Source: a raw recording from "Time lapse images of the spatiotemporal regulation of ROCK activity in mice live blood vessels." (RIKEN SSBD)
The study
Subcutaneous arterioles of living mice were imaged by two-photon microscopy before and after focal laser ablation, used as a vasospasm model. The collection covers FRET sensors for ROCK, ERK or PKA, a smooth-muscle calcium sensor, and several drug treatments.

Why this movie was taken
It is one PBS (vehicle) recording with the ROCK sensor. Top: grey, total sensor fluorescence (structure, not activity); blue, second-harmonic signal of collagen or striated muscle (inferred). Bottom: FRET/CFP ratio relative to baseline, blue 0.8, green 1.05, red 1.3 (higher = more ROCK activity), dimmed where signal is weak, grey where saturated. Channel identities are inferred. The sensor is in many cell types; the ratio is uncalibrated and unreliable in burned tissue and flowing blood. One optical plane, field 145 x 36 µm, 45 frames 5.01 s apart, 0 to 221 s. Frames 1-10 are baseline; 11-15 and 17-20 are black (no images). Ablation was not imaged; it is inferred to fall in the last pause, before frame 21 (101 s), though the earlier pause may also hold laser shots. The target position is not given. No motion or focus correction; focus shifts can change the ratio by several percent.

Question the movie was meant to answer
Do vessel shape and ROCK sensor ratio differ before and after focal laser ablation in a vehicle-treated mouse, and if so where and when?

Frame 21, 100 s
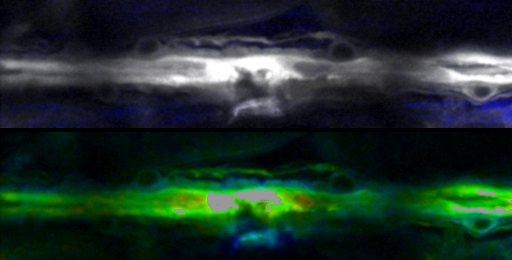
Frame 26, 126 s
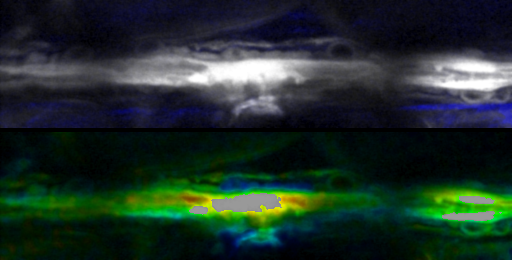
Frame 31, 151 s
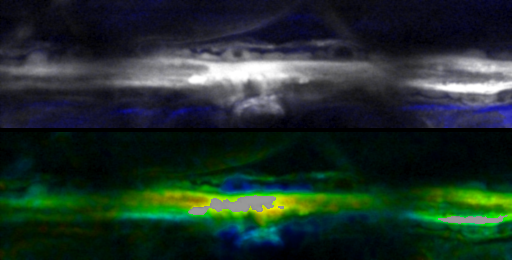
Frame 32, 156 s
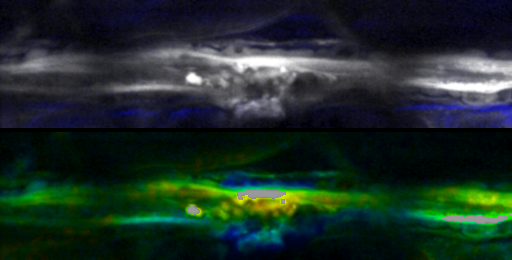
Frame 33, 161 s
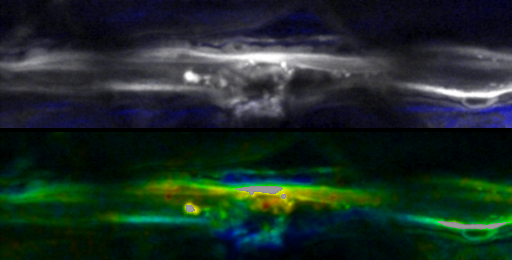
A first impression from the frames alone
Neighbouring wall layers shift in opposite directions: outer layer sinks while the adjacent lining rises. The frames show the scalloped layer, probably smooth muscle, reading 6-8% below baseline at 100 s and about 0.87 by 126 s. The lining a few micrometres inside it climbs from about 1.11 to 1.19 by 116 s. The low stretch is about 25 µm long, faces the wound, and outlasts the reopening, while the same layer is near baseline farther along. A single focus shift does not easily explain opposite, progressive changes in touching layers. The continued fall after injury also suggests an evolving process rather than only instant burning. By inference, damaged muscle may lose ROCK activity, ATP or pH control, or cleave its sensor, while endothelium raises ROCK; light bleeding from the near-saturated core is an alternative.

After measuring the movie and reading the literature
Low-signal patch in vessel wall facing laser wound
After a laser wound to one side of a small artery, the outer, probably muscle, layer directly across from it had the lowest sensor ratio of that wall in four of five recordings, in this one ending sharply after some 26 µm and sitting on a lining whose ratio rose; what causes it was not tested.

What cannot be settled comes first: cell identity, cell death, wrapping of individual cells, and ROCK dependence were not testable in these movies.

The arteriole is closed when imaging resumes at 100 s, with a burn at its lower wall. Across the bright core, a layer between the outermost scalloped line and the lining reads 0.922, then 0.870 at 125 s and 0.856 at 150 s, and stays there. The lining beneath goes from 1.08 to about 1.15 and back. The stretch is about 26 µm long with abrupt, fixed ends. The first reader's observation is therefore present.

Its emphasis needs changing. The fall during imaging is not exceptional along the wall (8th of 52 windows), and most of the deficit is already there in the first frame. The lining also rises on both sides. What stands out is a low level at one position. With windows centred on the burn or the saved target, the wall opposite the wound has its lowest late ratio there in 4 of 5 testable movies: 0.876, 0.915, 0.945 and 0.910, against minima elsewhere of 0.973, 0.931, 0.991 and 0.963, and the minimum lies within 3.4 µm of the wound's axial position. The facing wall of 200617 is negative; its low stretch is on the wounded wall. In 200707_01 the wound could not be placed. In 191212_5b one ring-shaped cell facing the target falls to 0.91-0.93 while both measured neighbours rise. The paired lining rise exceeds the rest of the wall in 2 of 5.

Bleed from the core is unlikely: the band outlasts the brightness, and at equal lining brightness it reads about 0.86 inside and 1.0 or more outside. Smoothing and colour clipping limit precision but would not create the band; it is a single plane without projection. Raw channels were not available.

My explanation is anatomical and untested. Smooth-muscle cells wrap round arterioles, endothelium runs lengthwise (established knowledge). Muscle hit on one wall would appear on the opposite wall at the same axial position, beneath which lies uninjured lining. Direct damage to the far wall is the main rival. Because burned debris also ends at 0.86, and metabolic injury can lower FRET sensor ratios, a regulated ROCK shut-off is less likely than injury.

That injury can lower a ratio is known (nearest opened: PMC8471286). The facing position was not found in print, but the source paper could not be read. Averaging the wall near a wound may mix injured and responding cells.

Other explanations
1. Bleed or scatter from the bright core (about 8%). Against: the band stays near 0.86 as the lining dims from 0.82 to 0.50 and saturated pixels fall from about half to none; at matched lining brightness (0.4-0.6) it is 0.85-0.86 inside the band and 0.995-1.047 outside (few columns at some times, one frame only 2). Sharp lateral ends are not expected of haze. Raw channels could not be checked.
2. Focus shift or different cells in plane (about 10%). For: the vessel collapsed in the gap. Against: the band persists through reopening, tracked rings diverge, and the position matches the wound in 4 of 5.
3. Direct heat, cavitation or acceptor photodamage on the far wall (about 15%). For: the first frame is already low, and most of the deficit exists before imaging resumes. Against pure bleaching: a further fall over 50 s. It does not readily explain sparing of the lining between.
4. True ROCK shut-off in living muscle (about 10%). Not excluded; burned debris reaches the same ratio.
5. Is the lining rise special to the site? In the main movie it also occurs on both flanks (1.076 to about 1.13; 1.02 to about 1.10-1.12). It exceeds the wall median in the main movie (0.057 against 0.022) and 200707_03 (0.048 against 0.005), not in 191220_2a or 191212_5b. The lining rise is thus not a consistent partner of the low layer.

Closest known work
Nearest opened: PMC8471286 (read), where a YFP-based FRET sensor loses ratio in metabolically injured cells, partly through acidosis, checked with a null sensor. Same: injury can lower the ratio. Differs: cultured cells, ATP sensor, no vessel.
PMC2974648 (opened, passages): ATP directly changes CFP-YFP sensor ratio. Same: another non-kinase route. Differs: purified proteins.
PMC11548655 (opened, passages): a ROCK FRET sensor that cites the earlier ROCK sensor of Li et al. 2017; cultured cells.
PMC4188025 (opened, passages): two-photon FRET calcium imaging of arteriolar muscle in mice; no laser wounding in the passages found.
PMC7383902 (opened, passages): review of intravital FRET sensors; this pattern was not in the passages found.
PMC10942987 (not opened, abstract only): ischaemia and arteriolar muscle.
Left as new: the position of the low layer, across the lumen and level with the wound, in 4 of 5 testable recordings. That injury lowers a FRET ratio is known.

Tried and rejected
First the tests that went against the reading. Size of the fall in the burn-centred window: rank 8/52 in main, 14/51 in 191212_5b, 10/52 in 191220_2a, 26/52 in 200617 (+0.015); only 200707_03 ranks 1/52. Facing wall of 200617: not low. Lining rise: not above the wall median in 191220_2a or 191212_5b. Bands in a check were chosen after looking; a check replaces them with burn- or target-centred windows, although wound centres in main, 200707_03 and 200617 were still judged by eye.
Bleed-through: disfavoured. Movie-wide drift: the far-field reference moves 1.054 to 1.004 while the flanks rise, so it cannot make the band, but contributes to the late lining decline.
Box tracking in 191220_2a slid off the cell; its later values (1.0-1.04) were not used.
Processing: the movie is one optical plane, with no projection. Spatial smoothing mixes a few pixels and the colour scale clips at 0.8 and 1.3, so sharpness and the lowest values are limited by rendering; neither would create a 26 µm band at 0.86. Black pauses hide the onset. Raw channels could not be recovered, so saturation and unmixing effects remain partly open.

